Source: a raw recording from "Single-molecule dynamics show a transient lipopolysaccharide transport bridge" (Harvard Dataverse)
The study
The authors label one subunit of the LPS transport machine (LptA, B, C, D or E) with dye in bacteria (inferred to be live Escherichia coli) and record single molecules by TIRF, which lights only the side of each cell next to the coverslip. By general knowledge, these proteins carry LPS from the inner to the outer membrane.

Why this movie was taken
It is one of many recordings comparing cells with and without arabinose induction of extra wild-type LptC; this one is induced (concentration unknown). Grey spots are LptB, the cytoplasmic ATPase of the inner-membrane complex (tag and dye unknown). Single panel, no cell outlines. 150 frames, 0.10 s apart, 0 to 15.2 s, the start of a 51 s recording; no stimulus during the movie. The 30.7 µm square is a spot-rich crop, enlarged 2x (0.080 µm per pixel), lightly smoothed, with one static background subtracted and fixed contrast; the brightest objects saturate. No bleach or drift correction. Spots are diffraction-limited and can vanish by bleaching, blinking or leaving the lit zone; some may be dye on the glass. Brightness and spot counts cannot be compared between movies.

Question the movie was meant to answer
How do individual LptB molecules move when extra LptC is induced?

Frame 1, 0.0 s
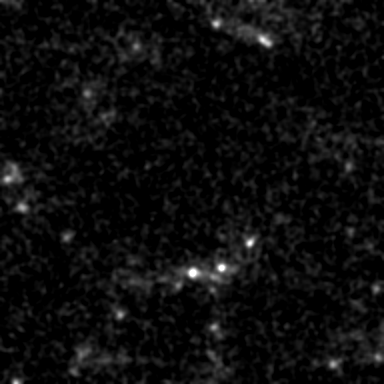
Each Lpt machine carries LPS across the envelope, and LptB is its motor. From other work, two LptB subunits sit on the cytoplasmic face of LptF and LptG, and their ATP cycle drives LPS out of the inner membrane onto LptC, along an LptA bridge through the periplasm, and into LptD-LptE in the outer membrane. LptC's single transmembrane helix packs against LptG and LptF, and its periplasmic domain docks LptA. LptB is thus a handle on the whole inner-membrane complex: a free complex should diffuse in the membrane, whereas one bridged to the crowded, slow outer membrane should be held nearly still. Extra LptC could fill complexes lacking it and favour bridging, or compete for LptA and leave complexes unbridged; LptB's motion should help tell these apart.

At this first instant, LptB appears as sparse, compact spots, several lying in faint elongated hazes that are probably cells, such as the one holding the two brightest spots. That haze may combine fast or out-of-focus LptB with cell autofluorescence. The brightest spots may carry more than one dye, plausible for a dimer, but saturation prevents counting. One elongated spot could be two neighbours or one moving molecule. A single frame cannot separate bridged from free complexes, or either from dye on glass.

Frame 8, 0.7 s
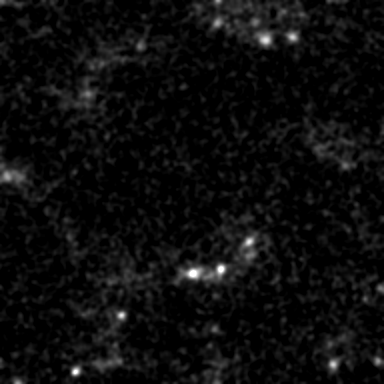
LptB is showing two behaviours side by side: some molecules are held in place while others roam. The two brightest spots and their neighbour stay within about 0.1 µm for 0.7 s, whereas a freely diffusing inner-membrane complex, at rates typical of other membrane proteins, should wander several tenths of a micrometre. That is what bridging to the outer membrane through LptC and LptA would produce, though dye on the glass would also hold still.

Around these anchored spots the haze rearranges from frame to frame, which favours blurred, mobile LptB over steady autofluorescence as its main source. One spot sharpens beside the brightest at 0.4 s and is gone by 0.5 s, perhaps a molecule pausing briefly, or a blink. In the upper cell a spot appears at 0.5 s and persists, as if newly captured or switching on. The elongated spot there becomes compact, so motion or a second molecule had probably stretched it. Near the left edge one spot is lost after the first frame, by bleaching or escape, while another only flickers in place, and in the lower left corner a new spot settles from 0.6 s.

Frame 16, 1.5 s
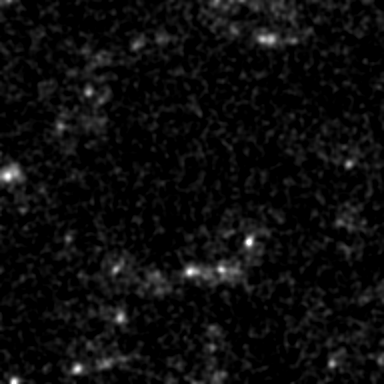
LptB's two populations persist, and the held molecules stay put for longer than a pause would need. The left bright spot, its upper neighbour and the isolated spot below left each stay within about 0.1-0.2 µm for another 0.8 s, so they are probably complexes tethered through LptC and LptA, although dye on the glass still fits.

The right bright spot tests that tether: it is compact until 1.1 s, dissolves into the surrounding haze at 1.2-1.4 s, then reappears at nearly the same place by 1.5 s. A blink of a still-anchored dye is the simplest reading; release and recapture of LptB at one site is possible but unproven. The haze beside it keeps changing shape, as expected from mobile LptB blurring within each exposure.

In the top cell, one spot becomes a close pair, probably a second molecule settling or switching on nearby, while its neighbour dims. In the upper-left region, a spot that appears at 1.2 s persists, a candidate capture.

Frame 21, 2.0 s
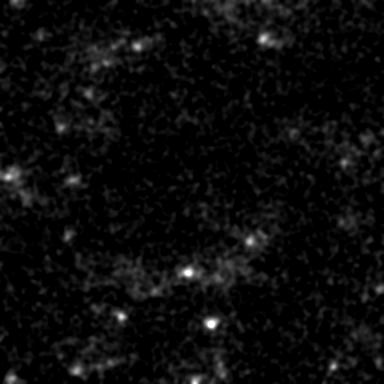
LptB's held population is turning over: one site gains a stable molecule while another flickers. Below the central cell, a patch of weak haze gives way to a compact spot at 1.6 s, which then stays within about 0.2 µm and brightens strongly by 1.9-2.0 s. That is what capture of a roaming complex into an LptC-LptA bridge would look like; dye switching on could also explain the onset. The later brightening could be a second labelled LptB or movement deeper into the lit zone.

The right bright spot vanishes at 1.6 s, returns within 0.1 µm at 1.7-1.8 s and is lost again by 1.9 s. Repeated return to one point favours a blinking, anchored LptB, but the bright haze there at 1.6 s keeps brief release and rebinding possible. The upper neighbour holds position and the isolated spot below left stays within about 0.2 µm beyond 2 s. The left bright spot, however, has shifted about 0.4 µm along the cell since the start while its neighbour did not, so its tether is looser or a second molecule has taken over. The upper-left candidate capture dims a little but stays within about 0.3 µm, so its hold continues.

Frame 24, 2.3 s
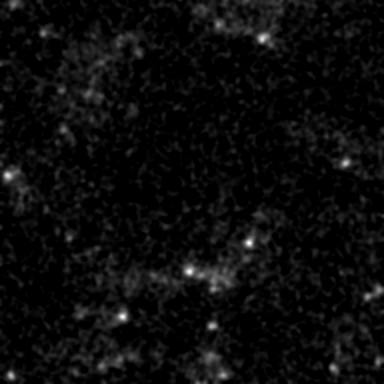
LptB keeps exchanging between held and unheld states, but this interval shows how much dye behaviour can imitate that exchange. The recent arrival below the central cell stays bright to 2.1 s, then drops sharply at 2.2 s and dims again by 2.3 s, while shifting only about 0.2 µm. A complex released from its LptC-LptA bridge should wander or blur, so loss of one of several dyes, or a drift out of the lit zone, fits better. That supports a second labelled LptB as a possible cause of its earlier brightening.

In the central cell, the left bright spot stretches at 2.1 s but is compact again by 2.2 s at nearly the same place. A second LptB passing close by could cause this without the anchor letting go. A small spot sharpens from the neighbouring haze at 2.2 s and is still there at 2.3 s, a candidate capture still too brief to call. The upper neighbour and lower-left spot hold position.

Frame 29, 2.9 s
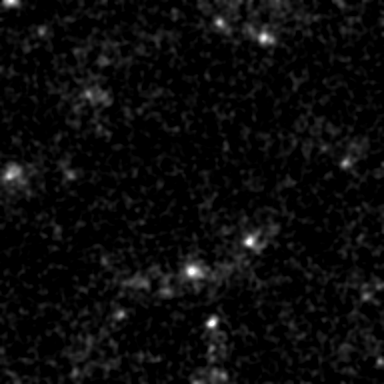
LptB stays held at several sites, but the light from those sites flickers. The molecule below the central cell fades almost to background by 2.6 s, then recovers within about 0.3 µm and is bright again by 2.8-2.9 s. This weakens my earlier suggestion that one of several dyes had been lost, since bleaching does not reverse. Blinking, or an anchored LptB moving in depth through the lit zone, fits better; replacement by another complex is possible.

In the central cell, the left bright spot dissolves into haze at 2.8 s and returns at 2.9 s, broader and about 0.2 µm toward that haze. A mobile LptB joining the site, or brief release and rebinding, could do this, as could a blink with a neighbour overlapping. The small candidate capture there is lost by 2.4 s, so it was at most a pause.

The upper neighbour keeps its position, while the lower-left molecule dims without roaming, probably through its dye or depth. Near the left edge, a faint spot is back at 2.6-2.9 s within about 0.3 µm of where one sat at 1.8-2.1 s, so a blinking anchor fits at least as well as a new capture.

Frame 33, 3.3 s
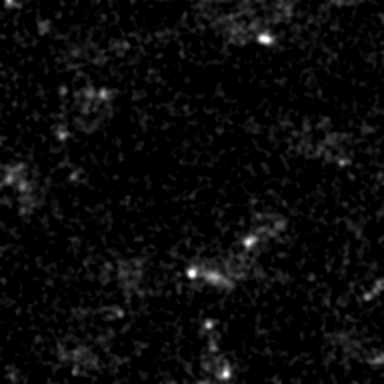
LptB now shows its roaming state most clearly beside a molecule that does not move. In the central cell, the left bright spot keeps its centre within about 0.1 µm and is compact again by 3.3 s, so its earlier breadth was probably a neighbour overlapping it. Next to it, weak haze gathers into a broad patch at 3.2 s, then becomes a streak about 2 µm long at 3.3 s. A membrane-bound complex, at typical rates, should cover only a few tenths of a micrometre per exposure. The streak is therefore probably several mobile molecules, or LptB moving free in the cytoplasm, so my reading of the haze as unbridged complexes was too narrow.

The lower-left molecule brightens at 3.0-3.1 s and dims again in place, supporting a dye or depth effect on an anchored LptB. In the top cell, the left spot is gone by 3.1 s, bleached or released, while its bright neighbour stays. A spot near the lower edge sharpens by 3.2 s and holds to 3.3 s, a candidate capture.

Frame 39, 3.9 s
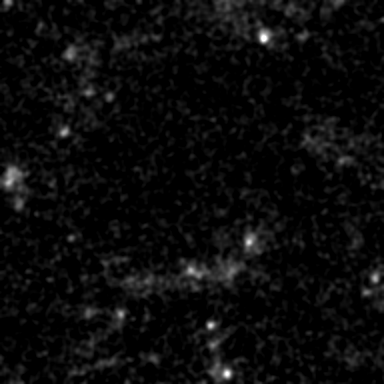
LptB's mobile pool keeps redistributing along the central band while its held molecules stay put. The streak beside the left bright spot does not travel away as a unit. It becomes an arc toward the upper neighbour at 3.5 s, then a broad, uneven patch by 3.9 s, which suggests many moving molecules rather than one. Weaker haze also develops on the other side by 3.6-3.9 s. The whole band spans well over one typical *E. coli* length and bends between segments, so what I called the central cell is probably several touching cells.

The left bright LptB dims from 3.7 s and looks broader at 3.9 s, yet its peak stays within about 0.2 µm. Dye loss or a depth change fits better than release. The molecule below the band again dims and recovers in place, supporting blinking or depth. The lower-edge candidate holds through 3.9 s, making a lasting anchor more plausible, though dye on glass would look the same.

In the right-hand cell, one LptB does neither: it stays a compact spot but has crept about 0.6 µm along the cell since the start, too slow to blur, as a complex diffusing slowly in the inner membrane might. In the upper left, a new spot persists from 3.8 s, still too brief to call captured.

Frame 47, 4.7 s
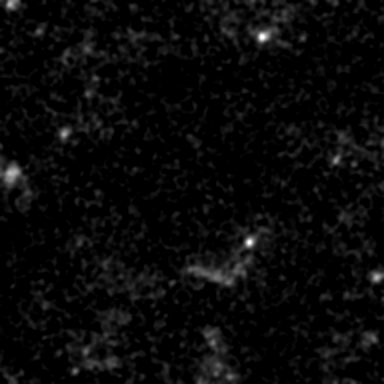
LptB's held population thins over this interval, with four lasting spots lost while the mobile pool stays visible. The left bright LptB in the band weakens to 4.2 s, flares into a compact point at 4.3-4.4 s, then gives way to a diffuse streak by 4.6-4.7 s. That recovery argues against the permanent dye loss I offered at 3.9 s; blinking, changing depth or exchange at the site fits better. The final loss could be release into the mobile pool, but bleaching against existing haze would look similar.

The lower-left molecule disappears at 4.3 s, and a faint streak lies along the same rod just beyond its site to 4.6 s. Release from an LptC-LptA bridge would look like this, but haze this strong also comes and goes there at other times. The molecule below the band flickers, then is lost by 4.6 s. The lower-edge LptB holds from about 3.2 to 4.6 s and disappears by 4.7 s, leaving broad haze. That hold would suit a bridged complex, but haze was already beside it, so release is unproven.

The upper neighbour, the bright LptB in the top cell and one upper-left molecule stay put, so anchoring persists elsewhere. The creeping LptB in the right-hand cell is now about 1 µm from where it began.

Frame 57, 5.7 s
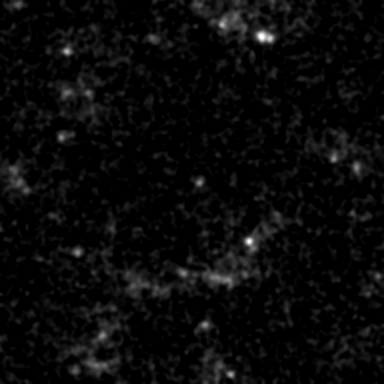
LptB's held population partly refills, while the pool in the band keeps moving without leaving its stretch of the cell. In the upper left, a compact spot appears by 4.9 s and stays within about 0.1 µm to 5.7 s, long enough to suggest capture into an LptC-LptA bridge, though dye switching on would look the same. Below the band, another spot sharpens by 5.4 s and holds, still only a candidate.

The band's left bright LptB does not return as a stable point, so lasting bleaching or release now fits better than a blink. The haze there shifts between streak and patch but never spreads evenly, so the cell outline probably confines the mobile molecules.

In the right-hand cell, the creeping LptB has covered about 1.2 µm along the cell, while a second spot, first seen near the cell end at 4.7 s, drifts about 0.3 µm the other way. The cell itself is therefore not sliding, and the first molecule is moving within it.

The upper neighbour stays fixed beside the mobile pool. In the top cell, the bright LptB also holds and gains a close partner by 5.7 s, after stretching at 5.4-5.5 s; a second molecule pausing beside it is likely. At the left edge, the bright patch breaks into weaker spots, suggesting mobile molecules rather than one anchored complex.

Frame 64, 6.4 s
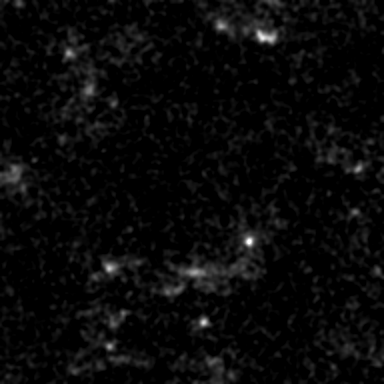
LptB's held population keeps changing members while the mobile pool runs along the cells. In the band, the upper neighbour dims briefly but stays within about 0.1 µm beyond 6 s, as expected of a stable anchor, or dye on glass. Below it, the 5.4 s candidate weakens and smears at 5.9 s, then sharpens within about 0.3 µm and stays bright. A bridge through LptC and LptA is now more plausible. At the band's left end, a new spot appears by 6.2 s and brightens; capture or dye switch-on could explain it.

Mobile LptB forms streaks about 2-3 µm long, in the band at 6.2-6.4 s and in the lower left at 5.8-6.1 s. Their repeated orientation suggests cell shape channels many molecules, probably including cytoplasmic LptB.

In the top cell, the close partner lasts through 6.4 s, too long for the brief pause I suggested. The isolated LptB left of the band and the lower-edge bright spot disappear, through bleaching, blinking or release.

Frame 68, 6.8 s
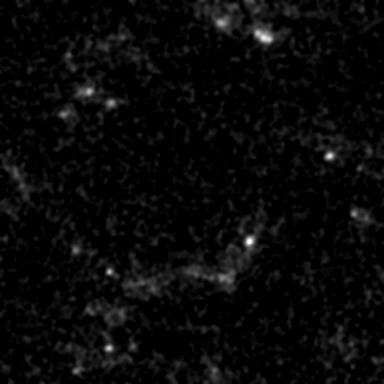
LptB keeps turning over at its held sites while the mobile pool in the band redistributes within a tenth of a second. The molecule below the band, held since about 5.4 s, drops sharply at 6.5 s and is nearly gone by 6.6 s. No streak spreads from its site, so bleaching, blinking or a depth change fits at least as well as release from an LptC-LptA bridge.

At the band's left end, the 6.2 s arrival dims but persists, shifting only about 0.3 µm, so capture becomes more plausible. In the right-hand cell, the creeping LptB dims at 6.5-6.6 s and then brightens sharply at 6.7-6.8 s, on the line of its earlier path and now about 1.7 µm from its starting point. The second spot, about 2.5 µm away near the cell end, is still faintly visible and hardly moves. One molecule slowly travelling past a nearly still one is what an unbridged complex beside a bridged one could look like.

The band's haze broadens into two patches at 6.6 s, then forms an arc toward the fixed upper neighbour. The weaker gap between patches could mark a cell boundary, though chance clustering is possible.

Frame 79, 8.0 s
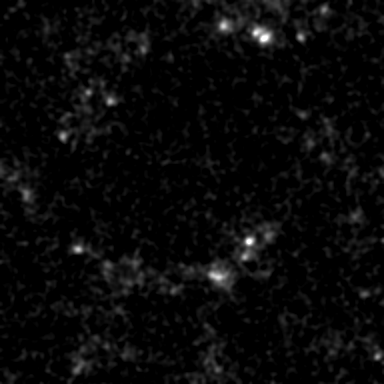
LptB gains a stable molecule beside the fixed upper neighbour, while the left end of the band loses one. About 1.2 µm from that neighbour, a spot emerges at 7.3 s, is bright by 7.8 s and dims by 8.0 s, never shifting more than about 0.2 µm. Capture of a mobile complex into an LptC-LptA bridge would do this; dye switching on would too. The left-end molecule brightens at 7.0-7.2 s, dims and is lost by 7.5 s, so its hold lasted little over a second. Bleaching or release fits.

Mobile LptB gathers into a thin streak at 7.8 s, then a compact, uneven patch at 8.0 s, too brief to call binding.

In the right-hand cell, the creeping LptB fades in and out but carries on along its path and ends about 2 µm from where it began. Since about 1.6 s it has advanced at roughly 0.3 µm per second, mostly one way. Ordinary diffusion with its step size would typically carry it only about half as far, so a chance run or a steady pull are both possible.

In the upper-left region, another spot holds from 7.3 to 8.0 s, a second candidate capture. The top cell's close pair separates clearly, supporting two neighbouring held molecules.

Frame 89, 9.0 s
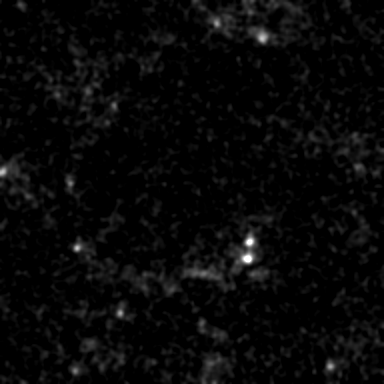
LptB beside the longest-held molecule now looks firmly anchored. The spot that arrived at 7.3 s recovers from its dip at 8.0 s and stays bright, and it and its neighbour each keep within about 0.2 µm to 9.0 s. A hold of about 1.7 s, next to moving LptB, suits a complex bridged through LptC and LptA. Dye on glass remains possible.

The compact patch in the band does not bind: it spreads into a streak by 8.3 s, contracts at 8.5 s, then forms a thin streak about 3 µm long by 9.0 s. That fits a crowd of mobile LptB confined by the cell.

In the top cell, one of the close pair fades into a weak shoulder, probably through bleaching or release. The spot to its left creeps about 0.5 µm over the second, which could be a loosely held complex or exchange between neighbours. In the upper left, one spot flares at 8.3 s and is gone by 8.5 s, while the lower-right candidate holds from 8.3 to 9.0 s.

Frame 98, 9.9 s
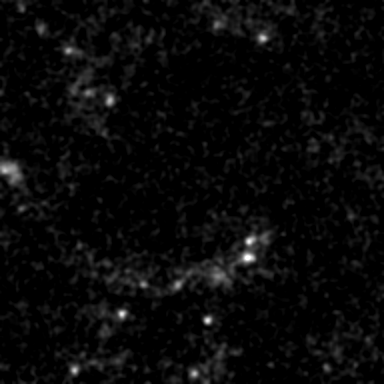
LptB's held population refills on one side of the field and thins on another. Below the band, weak haze gives way to a small spot at 9.3 s, which brightens by 9.6 s and stays within about 0.3 µm to 9.9 s. Gradual sharpening fits a complex slowing into an LptC-LptA bridge or moving deeper into the lit zone. The lower-left site, empty of a lasting spot since 4.3 s, is bright again by 9.2 s within about 0.2 µm of its old place; a fresh capture there and a dye switching back on look alike. In the upper left, one site is refilled from 9.1 s, another molecule, present since about 6.5 s, brightens in place, and a third lasts only to about 9.4 s.

Two isolated LptB spots left of the band fade in place by 9.6-9.8 s, and the lower-right candidate largely dims out. None leaves a streak, so bleaching, blinking or depth change explains them at least as well as release.

The pair near the band keeps its positions, extending the newer hold to about 2.6 s. Beside it, mobile LptB stays gathered in a shifting patch from 9.3 to 9.8 s, then loosens. This suggests local crowding or confinement, not stable binding.

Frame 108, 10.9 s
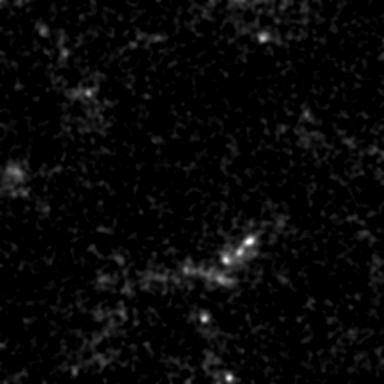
LptB swaps members at its held sites around the bright pair. The pair's lower member stays bright to 10.4 s and is gone by 10.6 s, while its upper partner stays fixed. A new spot about 1.8 µm away is already visible at 10.4 s, so it is a different molecule rather than the lost one relocated. It sharpens and keeps within about 0.1 µm to 10.9 s, a good candidate for capture into an LptC-LptA bridge, though dye switching on fits too. At 10.9 s another spot lies between it and the upper partner. This could be mobile LptB pausing, or the lost molecule returning about 0.8 µm from its old site.

The mobile pool alternates between patch and streak yet stays in the adjoining stretch of the band, supporting confinement.

Below the band, one molecule flickers and is lost by 10.9 s, while the other stays compact but wanders back and forth over about 0.6 µm, so its tether must be looser than that of the fixed upper partner. An upper-left hold of about 3.5 s ends by 10.1 s. A lower-edge spot appears by 10.6 s and persists, still a brief candidate.

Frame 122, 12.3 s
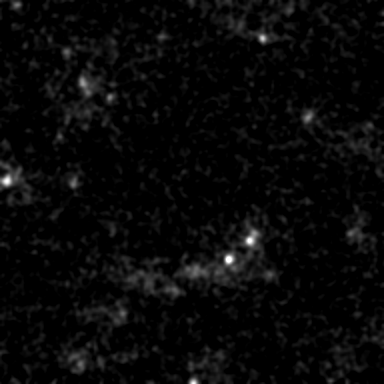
LptB's newest neighbour in the pair now looks firmly held: visible since 10.4 s, it stays within about 0.4 µm to 12.3 s, edging slowly toward its upper partner, which stays fixed. The spot between them at 10.9 s is gone by 11.1 s, so brief pausing of mobile LptB fits better than the lost molecule returning. Alongside, the mobile pool shifts from a dense patch to weaker haze several micrometres along the band, still confined while its neighbours hold.

Below the band, a long-held LptB dims at 11.4 s with haze just beyond it and vanishes by 11.6 s; release from its LptC-LptA bridge is possible, but weak haze was already there. To its left, another LptB holds for about 1 s, then fades in place.

At the lower edge, two LptB spots coexist from 11.1 to 11.6 s before the earlier is lost, so they are separate molecules. The right-hand molecule brightens without roaming, and the top cell's dims and recovers in place, consistent with blinking or depth changes.

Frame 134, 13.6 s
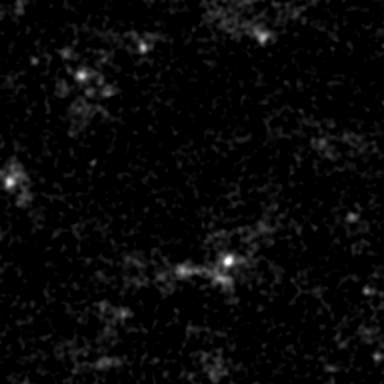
LptB loses its most rigidly held molecule here. The pair's upper partner, bright at 12.3 s, falls to faint haze at 12.4 s and is gone by 12.5 s with no lasting spot nearby. That haze is no stronger than usual in this cell, so bleaching could do this as easily as release from an LptC-LptA bridge, and its hold of about 12.4 s is only a minimum. The lower partner dims and recovers within about 0.2 µm, extending its hold to about 3.2 s.

Beside it, the mobile pool shifts between streak and patch. From 13.0 s one end of the streak stays put, sharpening into a spot by 13.4-13.6 s, perhaps a complex being captured from the pool. Below the band, LptB flickers at one point, suggesting an anchored molecule.

The right-hand LptB holds to 13.2 s, when a second spot about 2.3 µm away is already faintly visible. Only that one remains at 13.4 s, and it fades by 13.6 s, so it is probably another molecule rather than the first one relocated. The lower-edge LptB is also lost, while two upper-left spots persist from 13.0-13.2 s, candidate captures.

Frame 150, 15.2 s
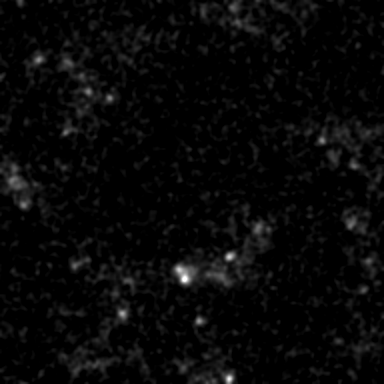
LptB's best-tracked molecule in the band stays held while its mobile neighbours keep rearranging. The bright spot first seen at 10.4 s remains until 15.2 s, when it dims and shifts slightly, giving a hold of about 4.8 s. The streak-end molecule I suggested was being captured at 13.6 s is gone by 13.9 s, so it only paused or blinked. Haze reaches back, and at 15.2 s two bright spots lie about 0.9 µm apart, one close to that earlier site. Repeated binding, a blinking anchor or crowding at a cell end could explain this.

To the lower left, LptB sharpens in place through 15.2 s, a probable anchor. The lower-edge LptB holds from 13.9 to 14.9 s; the spot about 2.7 µm away at 15.2 s is probably another molecule. The top cell's LptB disappears at the end.

Held and mobile LptB thus coexist to the last frame, but only uninduced cells can show whether extra LptC shifts their balance.

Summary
LptB is the ATPase motor of the LPS transport machine. From other work, it sits under LptF-LptG and pushes LPS onto LptC, then along an LptA bridge to LptD-LptE. A bridged complex should barely move, as an inner-membrane protein does when linked to the outer membrane in another system (TolA; PMC5852019), while unbridged complexes and free LptB should roam. Three kinds of motion appear here. Some LptB is held: the band's upper neighbour moves less than about 0.1 µm, apart from slight stage drift, from 0 to 12.4 s, while others jitter over 0.2-0.6 µm, such as the left bright spot (0-4.4 s) and a later arrival (10.4-15.2 s). One LptB in the right-hand cell creeps about 2 µm along the cell in 8 s. Other LptB forms haze that partly rearranges within 0.1 s, in streaks 2-3 µm long (3.3, 6.4, 9.0 s), and seems confined by cell shape. Held sites turn over: the left bright LptB dissolves by 4.6-4.7 s and new ones appear at 5.4, 7.3 and 10.4 s. Capture and release could explain this, but so could blinking, bleaching and depth changes.

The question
The movie answers partly. With extra LptC induced, LptB moves in at least three ways: nearly still (upper neighbour at 0.0, 2.9, 5.7 and 9.9 s), slowly creeping (right-hand cell at 0.0, 3.9, 5.7 and 8.0 s), or fast enough to blur within one exposure (haze at 3.3 and 9.0 s). No molecule was followed unambiguously from the haze into a held state or back. Hold times are minimum values because dyes bleach, and still dye on glass could mimic anchors, above all the most rigid one. Two uninduced recordings also show held and wandering spots and haze within cells, so this mixture does not need extra LptC. They give too few tracks to tell whether the balance changes.

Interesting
1. LptB reappears at the same places. The lower-left site is occupied at 0.0 and 2.9 s, absent at 5.7 s, and occupied again within about 0.2 µm at 9.9 and 15.2 s. Several such sites appear to lie at cell ends. A lasting outer-membrane docking site could recruit successive complexes, but a blinking dye is equally likely. Low confidence; label LptB and LptD in two colours, with fixed cells and glass-only controls.

2. LptB's mobile haze is probably many molecules, some perhaps cytoplasmic. Moderate confidence that it is mobile, since it fluctuates on the scale of single spots rather than camera noise; low that it is cytoplasmic. Use shorter exposures, co-label LptF, and test an LptB mutant that cannot bind LptF-LptG.

3. The creeping LptB barely shifts for about 1.5 s, then advances at about 0.3 µm per second, mostly one way, while another spot near the end of that cell hardly moves. Diffusion with its step size would typically carry it about 0.9 µm, so this may be an unbridged complex on a lucky run, or one being pulled. High confidence that it moves, low that it is directed. Track many molecules with cell outlines and a longer-lived dye, and compare cells depleted of LptA.

